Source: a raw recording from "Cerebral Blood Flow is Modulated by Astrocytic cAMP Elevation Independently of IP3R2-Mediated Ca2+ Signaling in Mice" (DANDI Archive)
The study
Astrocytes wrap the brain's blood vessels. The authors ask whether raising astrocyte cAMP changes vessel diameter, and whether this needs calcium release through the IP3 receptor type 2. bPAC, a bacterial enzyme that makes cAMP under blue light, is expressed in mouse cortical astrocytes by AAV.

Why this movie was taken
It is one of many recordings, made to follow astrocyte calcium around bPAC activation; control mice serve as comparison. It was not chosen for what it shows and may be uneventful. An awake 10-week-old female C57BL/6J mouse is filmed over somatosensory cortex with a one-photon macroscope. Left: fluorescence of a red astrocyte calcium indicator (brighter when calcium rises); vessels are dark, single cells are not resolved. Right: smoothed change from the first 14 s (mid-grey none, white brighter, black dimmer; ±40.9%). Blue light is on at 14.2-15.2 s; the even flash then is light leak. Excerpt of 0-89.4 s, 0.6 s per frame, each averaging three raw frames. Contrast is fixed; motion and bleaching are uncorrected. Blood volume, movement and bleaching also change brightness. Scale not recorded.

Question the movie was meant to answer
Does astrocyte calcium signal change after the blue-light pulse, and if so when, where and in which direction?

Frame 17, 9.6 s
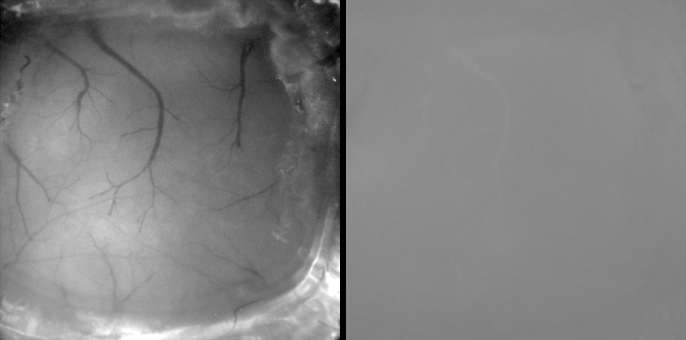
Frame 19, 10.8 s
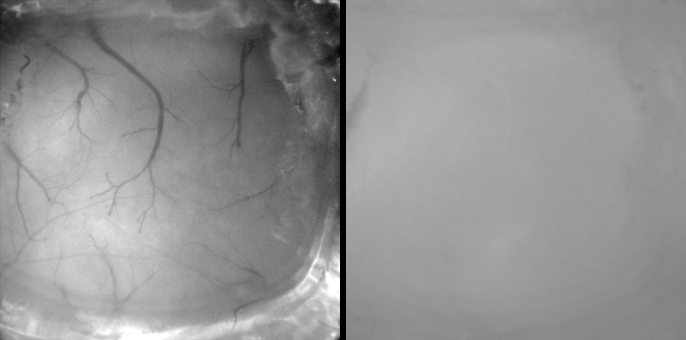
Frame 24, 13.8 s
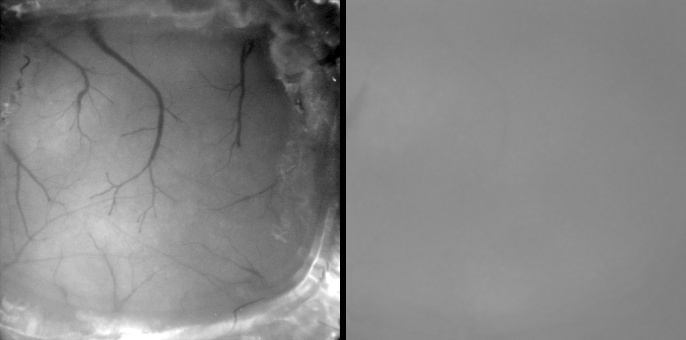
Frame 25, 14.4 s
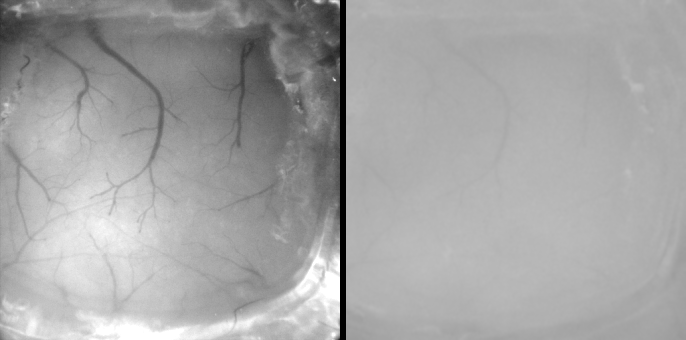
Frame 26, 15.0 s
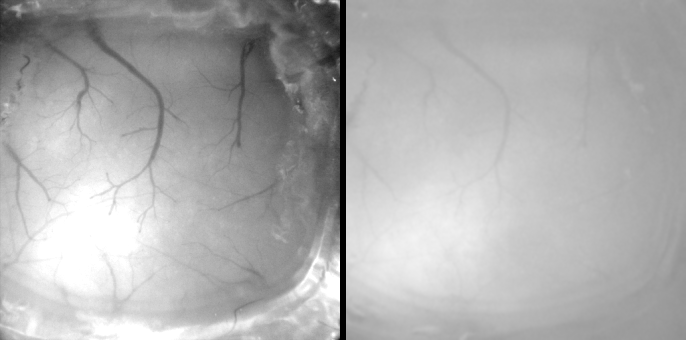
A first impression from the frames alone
Light-evoked and spontaneous calcium rises have different spatial maps in the same astrocytes. Seen: the pre-light rise is strongest on one flank (10.8-12.6 s), whereas the post-light rise is strongest around the central trunk's far branches (15.0-18.0 s), only seconds later and with the same baseline. Inference: one fixed map of indicator density cannot give both patterns, because the change is fractional. Local bPAC expression, blue-light dose, or recent depletion or refractoriness of the flank could differ.

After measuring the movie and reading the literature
Light-evoked and spontaneous astrocyte calcium maps differ
Calcium rises triggered by blue light are weighted toward a different part of the filmed cortex than the mouse's own calcium rises, but the light pattern looks alike in all three light-responsive mice, so uneven lighting or enzyme placement is a likelier cause than special cells.

First, what could not be tested. Whether the hotspot follows the beam, and where bPAC is expressed, cannot be known from these files. The cause therefore stays inferred.

Seen: the two maps differ. In this mouse the event just before the light was 1.48 times larger on the upper-left flank than in the lower-left patch, and five later spontaneous rises 1.19-1.28. Three seconds after the pulse the ratio was 0.91, 0.74 or 0.52, depending on how the decaying earlier event is subtracted, always below one. Relative to each recording's own spontaneous gain, light weights the lower left in 5 of 5 bPAC recordings from 3 mice. The stronger wording, that the peak itself jumps from flank to lower left, holds in only 2 of this mouse's 3 recordings. In 131 the peak stayed on the flank, and flank/lower-left 1.07 lay within spontaneous scatter, though left-right balance still changed.

Could processing produce this? Display clipping hides frames 27-29, and the three-frame averaging mixes light leak into frame 26. The leak is uneven here, contrary to the caption, so the striking 15.0 s hotspot is not safe evidence. The frames at 18 s are free of both. Percent change relative to the first 14 s includes the pre-light event, shifting ratios but not their order. Same-pixel ratios cancel resting brightness and offset. Smoothing cannot move a peak over 100 pixels. Blood volume and bleaching are uncorrected; the control's small decline also weights lower left, so a minor shared component exists.

The telling result is that unregistered light maps agree between mice, r 0.83-0.95. That argues against a peculiarity of this mouse's astrocytes and for something the preparations share: blue-light geometry or a standard injection site. The recorded flash does not settle which. It matches the hotspot in this mouse, but not in the other two, and it follows resting brightness.

Depletion of the flank by the pre-light event may add something here, since the one recording without such an event kept its flank peak. It is not needed: three bPAC recordings without a comparable preceding event show the same shift. Lasting photoactivation of the red indicator, known for R-GECO1, is unlikely because the one control returned to baseline within a frame.

The nearest work opened, PMC10487464, drives astrocyte calcium by blue light through a Gq receptor and shows no such map comparison in the passages read. The source paper was unreadable. What is left as new is small: optogenetic and natural astrocyte calcium rises in these recordings are not spatial copies of each other, most likely because the drive is uneven.

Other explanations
1) Refractory or depleted flank after the pre-light event: about 7% as main cause. For: UL/LL 0.91/0.90 with a preceding event (main, 128), 1.07 without (131), and only in 131 does the peak stay on the flank. Against: 131, other3 and other2 had no comparable preceding event, yet all three show the lower-left shift in light/gain; main/131 light ratio vs main event r -0.33, and 128/131 vs 128 event 0.05. A contribution in this mouse is not excluded; 131 is also a weaker response, and the n is 3 recordings.
2) Shared optical, background or blood factor in the lower left: about 8%. For: the control ratio also peaks there. Against: control change there is a decline of about 2-5% by 18 s while bPAC mice rise 20-75%; same-pixel ratios cancel F0 and camera offset.
3) Red-indicator photoactivation by blue light: about 3%. R-GECO1 shows it, half-life 0.56-0.94 s (PMC3586699). Control is at -0.2 to -1.1% by frame 27; bPAC mice last over 5 s. Indicator identity in control is assumed equal.
4) True regional difference in cAMP-to-calcium coupling: about 5%, see novel case.
5) Other, including movement: about 2%. Shifts between same-mouse recordings are at most 1.2 px; within-movie motion was not corrected.

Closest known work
Nearest opened: PMC10487464 (passages). Same: brief blue light on thinned skull, optogenetic calcium rise in cortical astrocytes, awake mice under a macroscope. Differs: Gq receptor rather than bPAC, vessels rather than calcium in the macroscope part, no evoked-vs-spontaneous map in passages read. Left as new: only that the two maps differ in these 5 bPAC recordings.
PMC6981284 (opened by passages): noradrenaline/startle drive astrocyte calcium; supports an arousal origin of spontaneous rises; no bPAC.
PMC12554215 (opened by passages): red-light adenylyl cyclase in cortical astrocytes, plasticity and blood flow, no calcium maps seen.
PMC3586699 (opened by passages): R-GECO1 photoactivation, artefact rival.
PMC11002016, PMC10245653 (abstracts only): cortical astrocyte calcium during behaviour, no optogenetic map comparison in abstract.

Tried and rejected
My first draft held that the light map is a pattern belonging to each mouse; rejected, since unregistered light maps correlate 0.83-0.95 between mice. Also withdrawn: the 15.0 s (frame 26) hotspot as calcium leading the flank, because leak is present and uneven; the leak-free version at 15.6 s is weak (main: 94% of peak at an unclipped box by the hotspot vs 82% at the flank, 90% at centre; LL itself clipped; not seen in other3, where boxes are 97-100%, partly clipped). Clipping as the cause: rejected with frames 31-33. Single-event bias: rejected in the main movie with later events and gain; not excluded for the event maps of 128, other3 and other2 (one event each), though gain gives the same direction. Flash as sole predictor: rejected. The s30 event map differs from the other spontaneous ones (r 0.19-0.65), probably residual light decay (not tested).

